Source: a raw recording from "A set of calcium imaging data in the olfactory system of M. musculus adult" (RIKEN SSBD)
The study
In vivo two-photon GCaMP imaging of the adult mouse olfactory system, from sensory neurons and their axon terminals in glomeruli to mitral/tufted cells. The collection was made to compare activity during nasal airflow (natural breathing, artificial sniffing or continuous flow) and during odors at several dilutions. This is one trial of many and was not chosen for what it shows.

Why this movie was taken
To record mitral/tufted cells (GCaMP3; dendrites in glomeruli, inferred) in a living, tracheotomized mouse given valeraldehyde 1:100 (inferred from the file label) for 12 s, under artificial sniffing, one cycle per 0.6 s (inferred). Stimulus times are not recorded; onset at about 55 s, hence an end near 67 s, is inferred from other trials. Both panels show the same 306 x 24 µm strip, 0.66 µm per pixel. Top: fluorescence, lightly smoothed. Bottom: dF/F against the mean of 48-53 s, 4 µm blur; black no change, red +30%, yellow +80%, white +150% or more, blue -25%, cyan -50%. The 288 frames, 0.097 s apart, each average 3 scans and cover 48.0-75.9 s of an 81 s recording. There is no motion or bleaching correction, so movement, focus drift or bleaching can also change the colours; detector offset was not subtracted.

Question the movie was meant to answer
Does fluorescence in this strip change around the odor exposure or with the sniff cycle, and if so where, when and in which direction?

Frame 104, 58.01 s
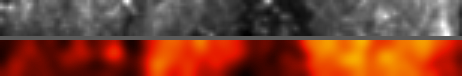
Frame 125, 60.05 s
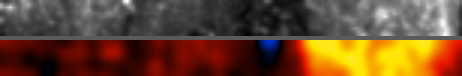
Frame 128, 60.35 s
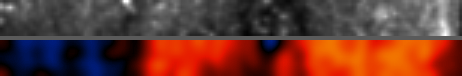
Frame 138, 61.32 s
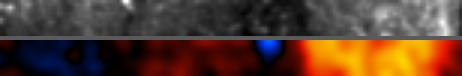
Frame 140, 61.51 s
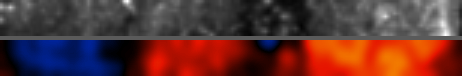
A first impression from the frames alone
The airflow-sensitive unit turns from strong excitation to below its pre-odor level during one exposure. Seen: the left dendrites rise with the right at 55.0-55.1 s, weaken from about 56 s, lie below reference from about 60.4 s and level near -12% on average, while the right stays strongly positive until odor offset. The notes report the same sequence in three more trials. Bleaching or fading odor delivery alone would not produce opposite signs. Inference: sensory adaptation, depolarization block of receptor neurons or growing glomerular inhibition. The reference level includes clean-air drive, so a value below reference may mean lost airflow drive rather than active inhibition.

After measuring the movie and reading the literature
An air-sensing glomerulus fades in odor, then stays low
In one mouse, a patch of smell-brain dendrites that followed each puff of clean air was excited by an odor in 4 of 4 trials, faded to below its starting level during the odor in 3 of 4, and after the odor, in 4 of 4, followed the puffs much more weakly and sank below its starting level; the cause was not tested.

The left unit follows clean air: before odor its calcium signal ripples at the 1.67 Hz sniff rate by 5.7-7.3% in all four trials, against about 1% in the middle and right units. At odor onset left and right rise together to about +60%. The left unit decays within 5 s, crosses its pre-odor level at 60.4 s and stays near -12%, while the right unit is still near +40% and the middle one above +10%.

The repeat is graded. Late-odor levels are -11.7, -6.8, -5.2 and -0.1% in files 7 to 10. Excitation and decay occur in 4 of 4 trials, a sustained negative level in 3 of 4.

The time after odor changes the interpretation. In 4 of 4 trials the left unit dips, returns to about baseline or slightly above, and falls again at 71-73 s to -15.5 to -18.6%, with no odor and with the neighbours within 2% of baseline. No late-odor level lies below this, so the negative values during odor do not need active inhibition; lost tonic drive is enough. This agrees with the first reader's caveat about the reference.

The clean-air ripple is also weaker after odor, 0.4-3.6%. The rhythm continues as ripples of about 1% in the neighbours, but their amplitude cannot show that airflow was unchanged; the middle unit's phase moved by about 40 degrees and the right unit's amplitude fell by about a quarter. One result counts against a simple story: in trials 7-9 the ripple is already weak at 68-71.8 s while the mean is at or above baseline, and in FOV1_10 the ripple starts to return while the mean stays low.

Late in odor the left unit still follows each sniff, about 0.1 s earlier than in clean air, which argues against complete depolarization block. I favour reduced sensory drive by adaptation at about 50%, with another component after odor. This is inference.

Could processing have made it? Three-scan averaging (0.097 s) slightly weakens a 0.6 s ripple equally before and after; added test ripples were recovered. The 48-53 s reference contains air drive and makes 'below baseline' ambiguous. Detector offset was not subtracted, so percentages are minimum sizes; colour-scale inversion does not change sign. The excerpt ends at 75.9 s, so recovery is unseen. Bleaching and drift do not fit.

Nearest known is PMC8059884: excitation followed by suppression in tufts with reduced glutamate. PMC4585128 supports peripheral adaptation. The likely source paper could not be opened. What ten searches did not find is the weakened airflow response and delayed low level after odor, seen in one unit of one mouse. The decisive test is axon imaging here with recorded airflow, with and without odor.

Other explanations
1. Glomerular/lateral inhibition of L, including presynaptic inhibition. For: L is low while R and M are active; the mean/ripple dissociation after odor fits an added inhibitory or tonic component. Against: L falls further 4-6 s after odor, when R and M are back at baseline. About 20%.
2. Lingering odor (slow clearance), giving unmodulated firing at 68-71 s and then after-suppression. For: the plateau without normal ripple and the delayed fall. Against: R and M return to baseline by about 68.5 s; does not explain the fall during odor. About 10%, and may coexist with adaptation.
3. Depolarization block of receptor neurons. For: strong odor, fast first rise. Against complete block: 3.5-7.1% sniff-locked ripple late in odor. Partial block cannot be told from adaptation. About 8%.
4. Weaker or altered nasal airflow after odor. For: no airflow record; L ripple smaller; M phase shifts by about 40 deg between pre and post, R amplitude is about 25% lower. Against: M amplitude not lower, R phase unchanged; cannot explain the fall during odor. About 8%, for the post-odor part only. The M/R ripples are in opposite phase and do not follow local brightness gradients (r within +-0.22), which argues against simple motion but does not prove nasal flow.
5. Focus drift, bleaching, display. Against: limited to the functional unit, neighbours stable, four trials. <3%.
6. Fading odor supply alone. Against: R remains +38%.

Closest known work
Nearest: PMC8059884 (opened in part): glutamate and calcium in mitral/tufted tufts; adapting, suppressive and biphasic (excited and suppressed, 26 of 748 glomerulus-odor pairs) glutamate responses; suppression often accompanies reduced glutamate, which it says could reflect sensory adaptation, receptor-level inhibition or less external tufted drive. Same: excitation then suppression; reduced drive. Differs: 2-8 s odors; in the passages read, no test of the clean-air sniff response after odor. Left as possibly new: the weaker clean-air response and delayed low level after a 12 s odor.
PMC4585128 (opened in part): 30 s odor habituates later glomerular odor responses but not nerve-stimulated ones, pointing to peripheral adaptation. Differs: no airflow response.
PMC5951802 (opened in part): glomerular habituation in prolonged odor, probably largely peripheral.
PMC4672005 (opened in part): mitral/tufted adaptation over sniffs, awake.
PMC13116878 (opened in part): basal glomerular activity depends partly on airflow; cites airflow responses in about 50% of glomeruli's axons.
PMC3027679 (opened in part): rat bulb slow rhythm needs nasal airflow.
PMC7335155 (opened in part): odor antagonism in sensory neurons; bears only weakly on this.

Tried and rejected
Sniffing stopped at 67 s: not favoured, since M and R keep ~1% phase-aligned ripples in 4 of 4 trials above surrogate frequencies; lower airflow is not excluded.
My first version said L goes flat and low at the same time after odor: withdrawn, because shorter windows show the ripple falls first.
'Largely lost for the rest of the recording': narrowed to 'weaker', since FOV1_10 shows 2.1% returning.
Ripple loss as a detection failure: rejected; an added ripple of 6.5, 3 and 1.5% in post-odor L of the main movie is read as 5.7, 2.3 and 1.2%.
Active inhibition as a necessary reading of negative values: rejected, as the post-odor level is as low or lower.
Bleaching, drift, saturation: rejected. Per-frame motion fits are confounded by activity in L and were not used.
'Same in three more trials': only in 2 of 3 for the negative level.

